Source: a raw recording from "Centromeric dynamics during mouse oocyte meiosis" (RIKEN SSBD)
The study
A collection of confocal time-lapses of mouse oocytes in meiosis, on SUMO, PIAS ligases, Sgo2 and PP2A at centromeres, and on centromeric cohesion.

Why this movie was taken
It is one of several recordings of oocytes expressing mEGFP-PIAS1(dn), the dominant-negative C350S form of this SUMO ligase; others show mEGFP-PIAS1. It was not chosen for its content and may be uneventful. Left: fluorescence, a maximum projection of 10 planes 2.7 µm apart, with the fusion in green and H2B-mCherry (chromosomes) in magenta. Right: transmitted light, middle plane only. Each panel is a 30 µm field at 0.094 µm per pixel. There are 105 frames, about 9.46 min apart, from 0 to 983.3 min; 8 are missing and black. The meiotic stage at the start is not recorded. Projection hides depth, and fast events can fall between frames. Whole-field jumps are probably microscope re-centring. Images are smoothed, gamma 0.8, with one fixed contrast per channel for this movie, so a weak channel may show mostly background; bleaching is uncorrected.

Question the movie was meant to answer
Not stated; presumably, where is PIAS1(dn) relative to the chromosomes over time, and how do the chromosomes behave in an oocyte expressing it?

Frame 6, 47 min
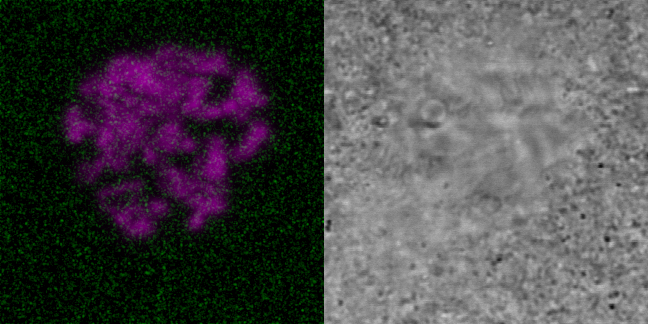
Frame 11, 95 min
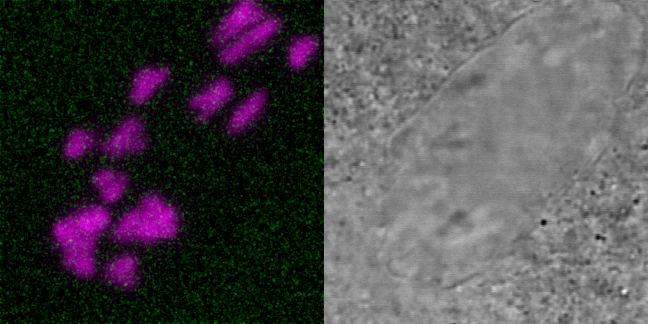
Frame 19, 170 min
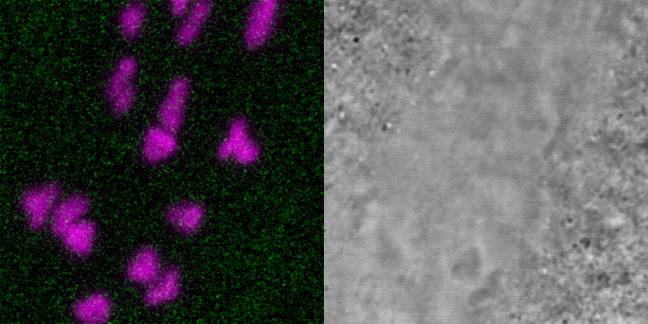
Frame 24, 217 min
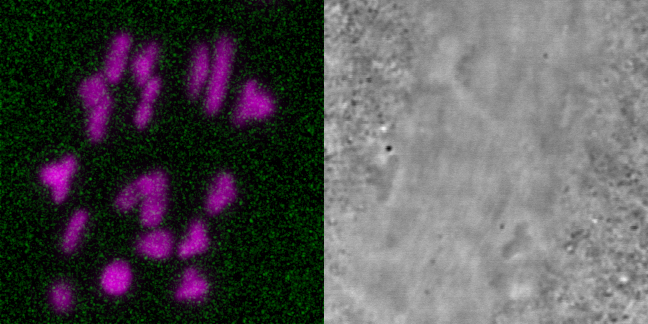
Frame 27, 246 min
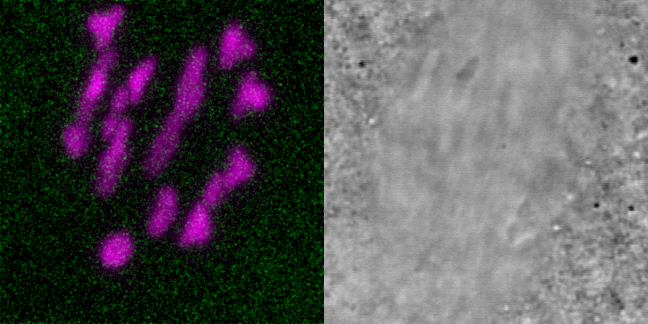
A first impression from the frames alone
The RING mutant of PIAS1 never visibly accumulates on chromosomes, unlike the RING-intact fusion in the same series. Seen: after breakdown (47 min) no chromosome-bound foci of mEGFP-PIAS1(dn) appear in prometaphase I, anaphase I or meiosis II, even when cytoplasmic signal is two to three times its pre-anaphase level. From the earlier comparison, signal over chromosomes is 0.85-1.15 times cytoplasm here; two mEGFP-PIAS1 oocytes gather foci at about twice cytoplasm, and three other PIAS1(dn) oocytes show none. Inference: stable chromosomal retention needs an intact RING, perhaps through Ubc9 binding or SUMO made locally by the ligase itself. If so, a mutant that does not concentrate at centromeres might act mainly on soluble or prophase nuclear substrates, which matters for interpreting any dominant-negative effect. Expression differences and weak binding remain alternatives.

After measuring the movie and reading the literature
Mutant SUMO ligase never gathers on egg chromosomes
In 3 of 3 mouse oocytes a SUMO ligase with a damaged active domain showed no build-up on chromosomes after the nucleus broke down (two of them were followed through the first division), whereas the normal ligase built up there in 3 of 3 oocytes, most strongly at or after that division.

PIAS1 is a SUMO ligase; the C350S form has a damaged RING. The key control, equal expression at anaphase, cannot be made here: contrast is set per movie and mutant cytoplasm is noisier than wild type then (CV 0.8-1.4 against 0.35-0.5). Raw planes, a centromere marker and FRAP are also missing.

The observation itself holds. In 3 of 3 mutant oocytes no green signal concentrates on chromosomes after breakdown. Two of them, L27 and L29, were followed through the first division; L22 was not seen to divide. In L27 the chromosome-to-cytoplasm ratio stayed at 0.78-1.02 with no foci above background. In 3 of 3 wild-type oocytes it was about 1.2-1.3 in prometaphase and peaked at 3.0-3.3 at or after anaphase I, with clumps and threads.

Several results limit this. In prometaphase the wild type is only slightly enriched, and 1.06 in early L15, so the contrast is mainly one of late stages. Ratios below one, probably from spindle exclusion, could hide weak binding. Adding the wild-type pattern to mutant frames shows that about a quarter of its strength would be noticed; a tenth would not safely be. A few mutant frames before or around breakdown exceed 1.1, where the mask covers the whole nucleus. Maximum projection weakens faint enrichment, but both constructs were treated alike.

Late frames with similar noise still differ: L27 0.92-0.98 against L17 1.72-1.75, and L29 0.98-1.01 against L15 1.44. In the germinal vesicle, wild-type signal follows H2B at frame 1 (correlation 0.58-0.70, 3 of 3) and the mutant does not (-0.22 to 0.03, 3 of 3), though levels there are unmatched and saturation is possible.

I infer that the RING lesion removes chromatin retention (0.75). Why is untested. The active ligase may make its own SUMO docking sites (0.4), the RING may have lost its fold, or bright wild-type threads may partly reflect overexpression. The nearest paper opened, PMC4907222, finds that inactive C351A PIAS1 still enters PML bodies through its SUMO-interaction motif, so inactivity does not always disperse it. That the mutant acts mainly on soluble or prophase substrates is unsupported.

The record has no text and the paper was not retrieved. Both constructs are labelled FigS2C, so the basic contrast is probably the authors' own panel. What may remain new is the detection limit and the germinal-vesicle contrast.

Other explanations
1. WT clumps and threads are partly overexpression products (0.45). For: lagging or displaced chromosomes and very bright clumps in WT; sustained WT but not C351A PIAS1 disrupts PML bodies. It would exaggerate the contrast; compatible with the main reading.
2. RING misfolding: the cysteine is a zinc ligand (established knowledge), so a binding surface may be lost independently of catalysis (0.3). Nothing here separates this.
3. Expression difference (0.15). Against: late noise-matched pairs still differ. For: at anaphase DN is dimmer and noisier than WT, contrast is per movie and time courses differ.
4. Saturation by excess mutant: possible for the GV contrast (0.3 there), poor after breakdown when signal is weak (0.05).
5. Weak binding hidden by projection, noise or spindle exclusion (0.2 for binding under about a quarter of WT; 0.03 for WT-strength binding, given the injections).
6. mCherry bleed-through making WT signal: unlikely, since WT green stays near zero just after breakdown with bright H2B and foci do not copy H2B.
7. Stage mismatch: applies to L22, not L27 or L29.

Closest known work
Nearest opened: PMC4907222 (passages read). Same: WT versus inactive (C351A) PIAS1 localisation in living expression systems. Differs: fibroblast PML bodies, and the inactive form stays, through its SIM. Left as new, if not in the source: loss of meiotic-chromosome build-up by C350S, with a detection limit, and the GV contrast.
PMC3050860 (passages read): PIAS1 speckles; C350S and other RING mutants in functional assays; mutant localisation not seen in the passages.
PMC7012886 (passages read): SUMOylation of PIAS1 aids PML colocalisation, residual via SIM.
PMC9194678 (passages read): SUMO at pericentromeric heterochromatin in mouse oocytes; no PIAS1 mutant seen.
PMC5222697 (passages read): GEI-17/PIAS needed for KLP-19 recruitment to the ring complex in worm oocytes.
PMC1762334 (passages read): PIASgamma depletion in human cells.
PMC10172491 (passages read): review of SUMO at centromeres.
Ding et al. 2018: not opened.

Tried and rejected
Low signal as sole cause (late noise-matched pairs; not excluded at anaphase itself). WT-strength foci missed through noise (injection). Bleed-through. Stage mismatch as whole explanation (L27 and L29 divide). A faint telophase glow suspected in L27 f55-56 was not borne out: ratio 0.96 at f56. WT L17 after f92 discounted: oocyte looks abnormal and display saturates. My earlier 10% detection limit was withdrawn, because that shift lies within the DN spread.
Projection and display: a 10-plane maximum of noisy images pulls weak enrichment towards 1 and may hide it, but was applied alike to WT, where enrichment is plain; it cannot create the contrast. Clipped black levels and per-movie contrast alter ratio sizes and prevent absolute comparison. Missing black frames were skipped; none can account for hours without build-up.

